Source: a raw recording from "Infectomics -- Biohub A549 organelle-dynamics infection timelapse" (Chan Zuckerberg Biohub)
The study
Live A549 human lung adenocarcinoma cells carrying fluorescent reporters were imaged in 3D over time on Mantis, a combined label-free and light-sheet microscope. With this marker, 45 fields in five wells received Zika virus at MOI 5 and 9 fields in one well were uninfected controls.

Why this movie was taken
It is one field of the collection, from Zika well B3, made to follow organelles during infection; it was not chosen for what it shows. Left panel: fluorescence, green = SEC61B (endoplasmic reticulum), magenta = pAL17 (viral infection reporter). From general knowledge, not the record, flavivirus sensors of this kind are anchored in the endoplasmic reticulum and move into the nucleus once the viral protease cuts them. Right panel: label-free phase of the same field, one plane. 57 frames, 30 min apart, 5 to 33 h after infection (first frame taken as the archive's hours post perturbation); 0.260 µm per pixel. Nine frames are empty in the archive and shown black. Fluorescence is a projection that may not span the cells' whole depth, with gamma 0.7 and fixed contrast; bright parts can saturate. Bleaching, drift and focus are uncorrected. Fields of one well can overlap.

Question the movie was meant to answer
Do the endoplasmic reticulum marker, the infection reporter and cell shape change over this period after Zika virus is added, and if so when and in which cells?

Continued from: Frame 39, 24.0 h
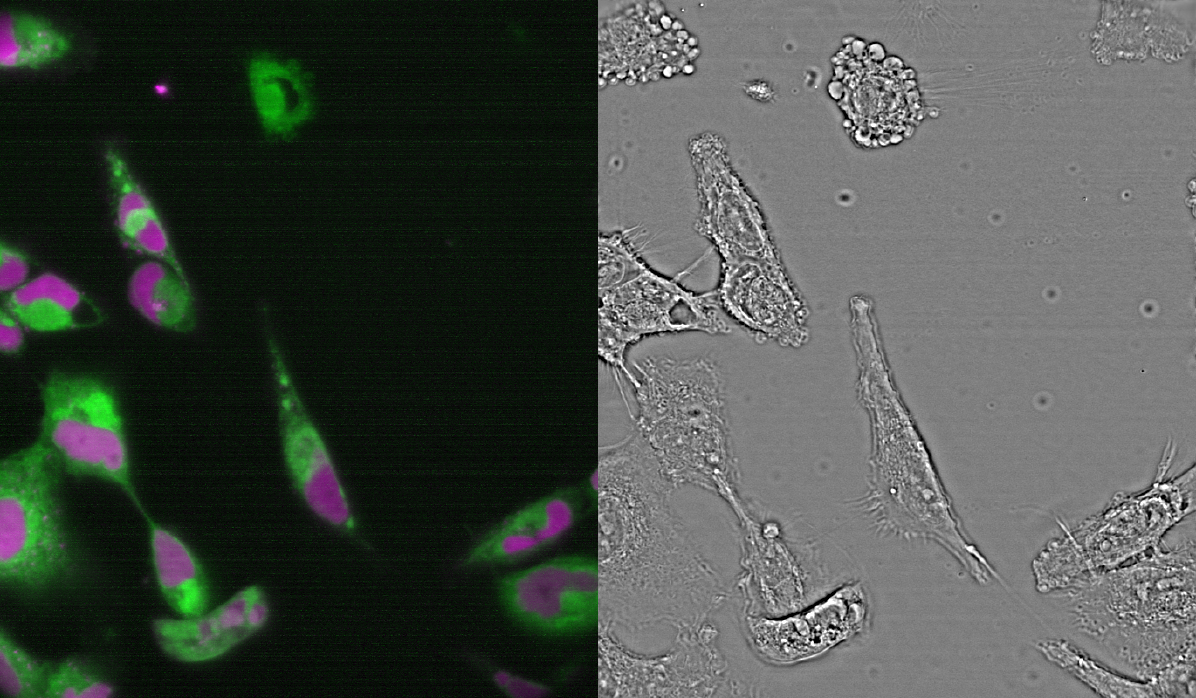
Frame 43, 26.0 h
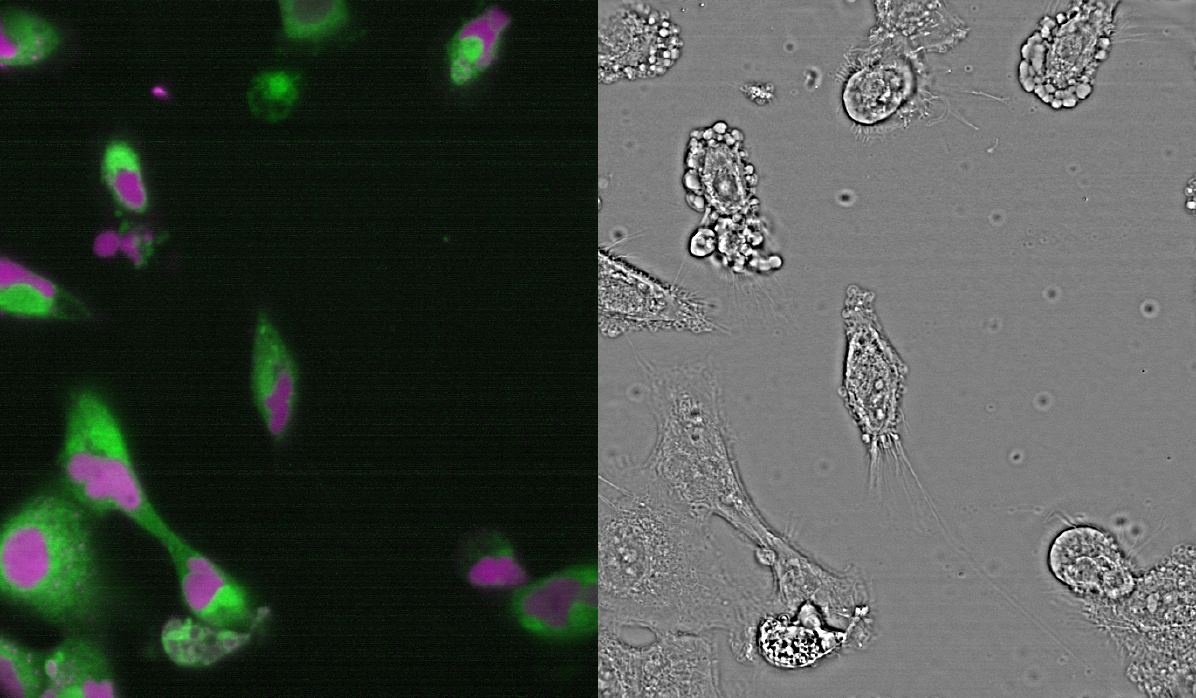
Several cells now die or begin to, and one comes from the positive group with remodelled ER. The long cell's lower daughter, whose crescent nucleus had bent around an ER mass, stays intact through 25.5 h. By 26.0 h it has broken into rounded pAL17-rich bodies with only scraps of SEC61B, fitting apoptotic fragmentation. Its nuclear reporter and ER mass make prior infection likely but not proven. Its sister, the upper daughter, contracts and blebs with its nucleus intact, so its fate is open.

The lobed lower cell's pAL17 compartments fade by 25.0 h, and its body shrinks into a coarse, vacuolated remnant, confirming death. The upper cell without pAL17 becomes a smooth sphere with weak SEC61B around vacuole-like spaces, unlike its earlier reversible blebbing. A cell beside the right-hand group rounds similarly by 26.0 h, with its SEC61B much dimmer but its nuclear pAL17 kept; swelling and lytic injury are possible.

The paired sister cells below survive, their SEC61B masses persisting, and one nucleus newly indents around its mass.

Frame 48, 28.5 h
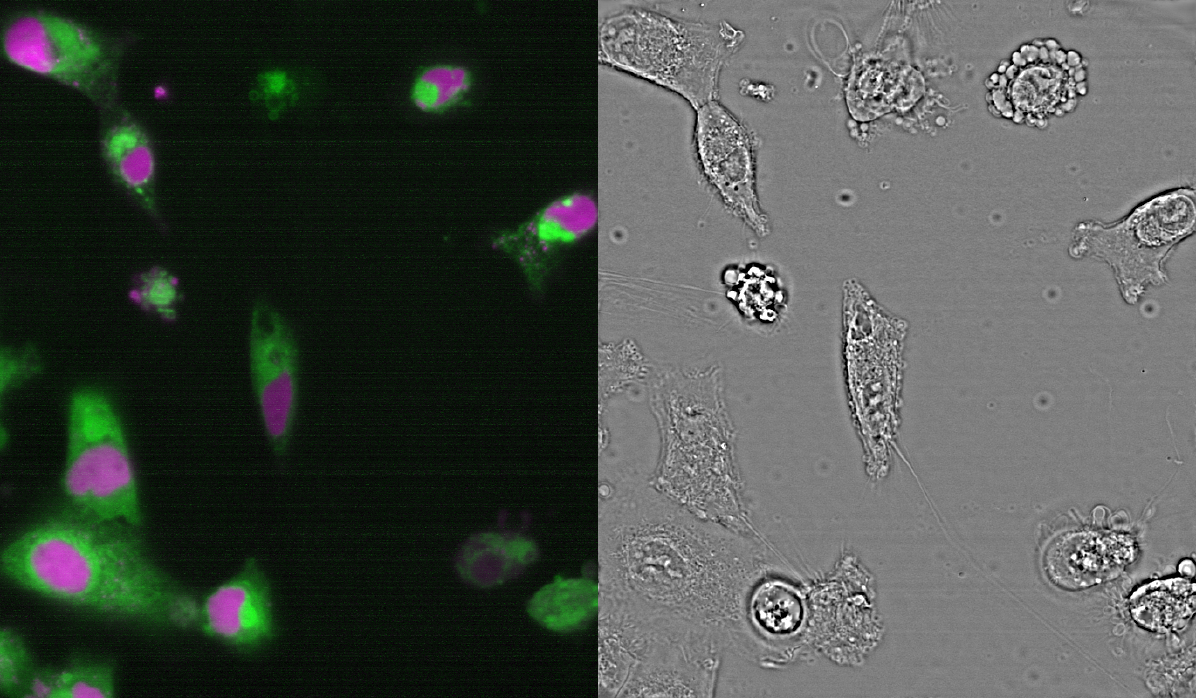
Two neighbouring cells on the right die in succession. The rounded one probably loses membrane integrity: by 26.5 h its nuclear pAL17 has abruptly dimmed and spread, and by 28.5 h almost all reporter is gone, leaving patchy SEC61B and balloon-like blebs. Membrane-bound ER outlasting a soluble pool fits lytic leakage, unlike the lower daughter's compact fragments, which still hold some pAL17. The cell whose nucleus was once kidney-shaped then collapses between 26.5 and 27.5 h into a granular, blebbing ball with coarse SEC61B clumps and no nuclear pAL17. It had carried a juxtanuclear ER mass without a clear reporter rise, so the reporter may miss some affected cells. The upper cell without pAL17 also becomes an irregular remnant; its infection was never readable.

The upper daughter recovers: it stops blebbing by 27.0 h, elongates and meets a strongly positive cell spreading in from above. The positive upper-right cell keeps blebbing around an intact nucleus bent over its ER mass. The middle cluster cell leaves at the side by 28.5 h with its mass intact.

The paired sisters lose their thin connection by 28.5 h, and the lower one's nucleus gains pAL17 while still indented by its SEC61B mass. The spindle cell's daughter gains clearer vacuole-like spaces, while its nucleus stays dim.

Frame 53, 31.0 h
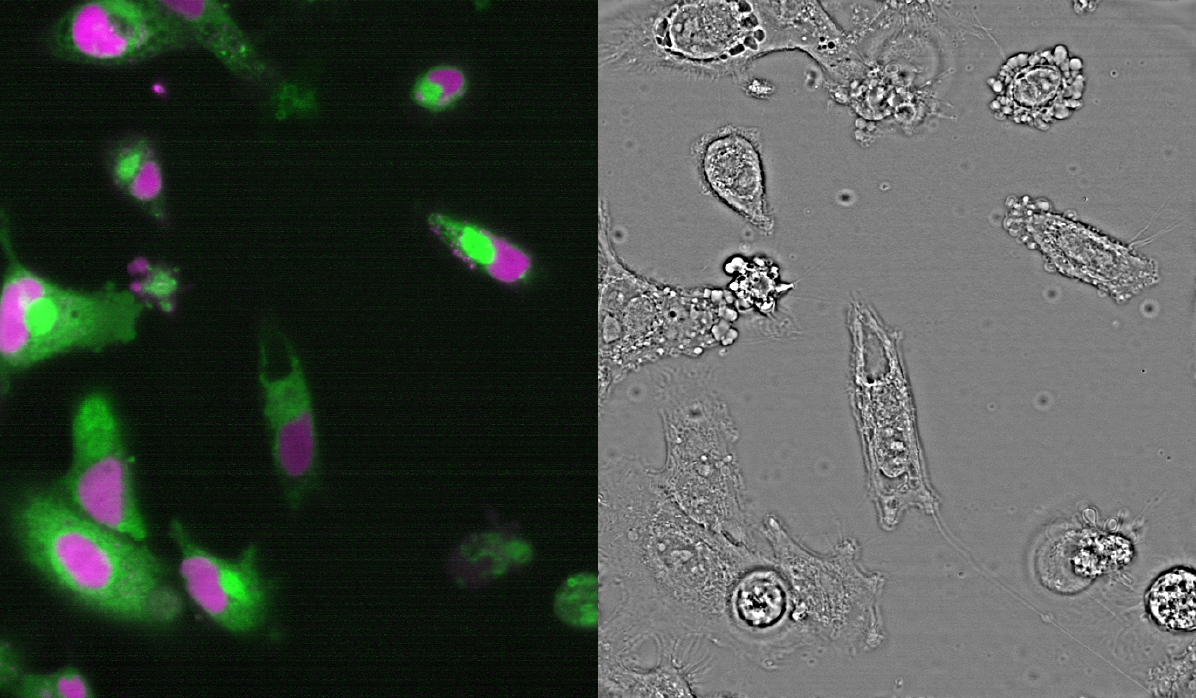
Juxtanuclear ER condensation now appears to be a stable state in living, motile cells rather than a sign of imminent death. The right-hand cell detaches, blebs and re-elongates, while its separate SEC61B patches join into one smooth mass by 29.5 h. Such merging of ER clusters into one perinuclear compartment has been filmed in Zika-infected cells (PMC10754076). A cell entering at the left edge by 31.0 h brings the same arrangement: a strongly pAL17-positive nucleus bent around a round mass, its onset unseen. The lower sister spreads again after 30.0 h; its nucleus becomes more oval but its mass remains.

The positive upper cell gains a ring of vacuoles around its intact nucleus as it loses its neighbour. In other work, Zika can cause ER-derived vacuolation ending in paraptosis-like death (reviewed in PMC6971992), but the vacuoles' origin is unmarked here. The SEC61B-free space in the spindle cell's daughter enlarges too, possibly a vacuole or a gap between processes, while its nucleus stays dim. The upper-right blebbing cell hardly changes and keeps its nuclear reporter, so it is not visibly lysed. The cell that collapsed at the right stretches briefly, then settles by 30.0 h into a granular sphere with no nuclear pAL17, probably dead.

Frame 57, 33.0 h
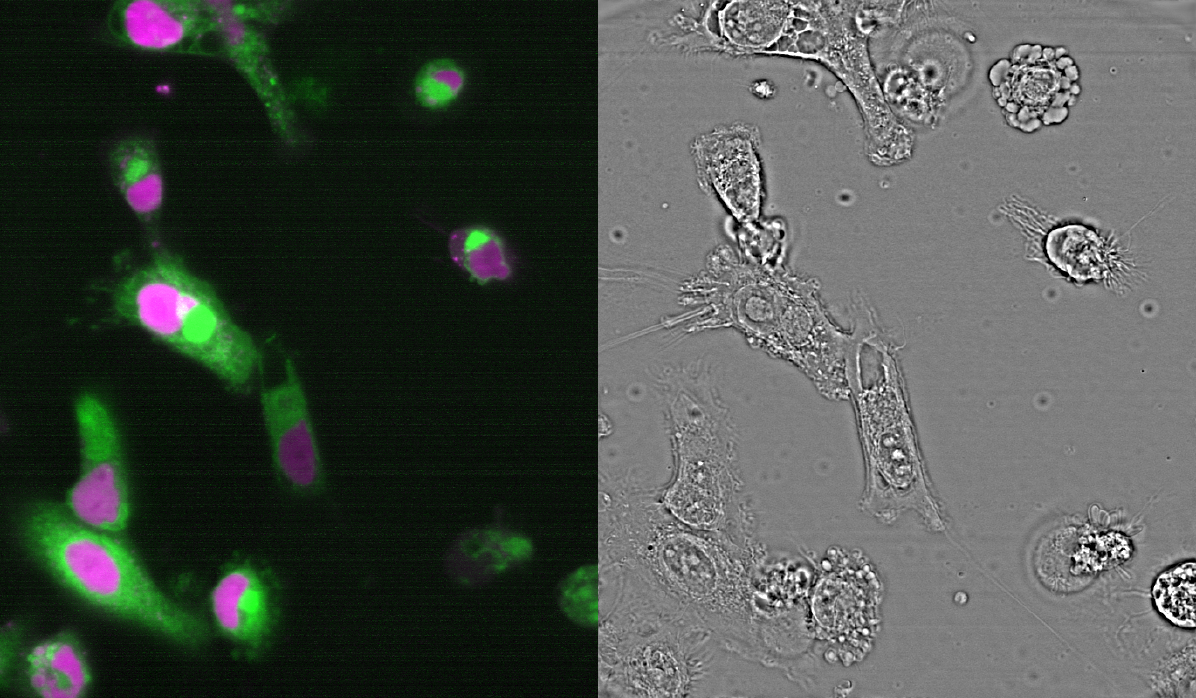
The juxtanuclear ER mass again proves compatible with vigorous movement. The cell from the left edge releases its tail by 31.5 h, crawls in and reaches the spindle cell's daughter by 33.0 h. Its SEC61B mass stays round while its bent nucleus becomes more oval, and pAL17 collects where they meet. The lower sister contracts and blebs, and its nucleus bends back around its mass, so this deformation partly follows cell tension.

The right-hand cell departs from that stability. It contracts at 32.5 h and by 33.0 h is a small body on retraction fibres, its SEC61B shrunken and its pAL17 dimmer and spread beyond a clear nuclear outline. Envelope failure in early death seems likelier than mitosis, but the movie ends first.

Reporter keeps accumulating in some nuclei to the end: since 22.5 h it has nearly doubled in the lower sister and risen by about two-thirds in the broad cell beside the upper sister, which has no compact mass. The spindle cell's daughter instead fades below its 22.5 h level. Uninfected fields show falling nuclear reporter, no compact masses and crowding by dividing cells, so Zika exposure is the likely cause of the switches, condensation and loss of cells here.

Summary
Zika translates and processes its polyprotein on the ER, so infection should reorganise SEC61B membranes and, if pAL17 works like similar sensors, send cleaved reporter to the nucleus. From 5 to about 14 h these A549 cells mostly migrate, bleb and respread while their ER stays largely a network. Nuclear pAL17 rises cell by cell: it doubles in the middle cluster cell by about 13 h, climbs in the long cell just before it divides at 11.0 h, doubles in the lower-edge and granular cells between 9.5 and 12.5 h, and doubles more slowly in a lower-cluster cell and the spindle cell by about 18 h. These last two divide near 20 h, losing nuclear pAL17 at envelope breakdown and regaining it afterwards. From about 15 h compact SEC61B masses form beside nuclei, including those of the middle cluster cell and the long cell's two daughters, and indent them by 18.5 h. The lower-cluster daughters condense their ER within about 2 h of division. Deaths begin at 22.5 h with the granular cell and continue to the end, though many mass-bearing cells stay motile for hours.

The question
Largely yes. Nuclear reporter rises mainly at 7–13 h in early cells and 12–18 h in later ones, while some cells enter already bright and others, such as the once kidney-nucleated cell, never clearly switch. SEC61B networks at 5.0 and 11.5 h give way to compact juxtanuclear masses at 16.5, 22.5 and 33.0 h, mostly in reporter-positive cells. Early blebbing and rounding are largely reversible; irreversible collapse appears from 22.5 h. In two uninfected fields, nuclear pAL17 falls, no compact masses appear in the frames compared, and cells fill the field, whereas here cover shrinks late. Another Zika well shows bright nuclei, masses and thinning. Zika is therefore the likely cause, though both controls share one well and no viral stain identifies infected cells. Bent or lobed nuclei alone are not informative, since uninfected cells have them too.

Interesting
In several cells the nuclear reporter rises hours before the ER condenses: the middle cluster cell's from about 7 h, its compact mass by about 15 h. Protease activity preceding visible replication compartments would explain this. In dengue-infected cells a similar sensor starts moving at about 8 h (PMC9640912), and in Zika-infected cells ER clusters holding viral proteins merge beside the nucleus (PMC10754076). The order is clear here in few cells. Staining for dsRNA and NS3 after imaging would test whether the masses are replication compartments.

Mitosis resets reporter location: nuclear pAL17 disperses, then returns in daughters within about an hour (10.5–11.5 h). Re-import of inherited reporter is likely and could be mistaken for new cleavage. I am confident of the timing, less of the source. A chromatin marker, a non-cleavable reporter and a protease inhibitor would test it.

Deaths differ: the long cell's lower daughter fragments by 26.0 h, another cell loses reporter while patchy SEC61B remains (26.5–28.5 h), and its neighbour collapses at 27.0–27.5 h without a clear earlier reporter rise. One cell that dies never carried detectable pAL17, so its infection cannot be judged. Apoptosis and lytic death may coexist. Live caspase and membrane-permeability dyes would tell.

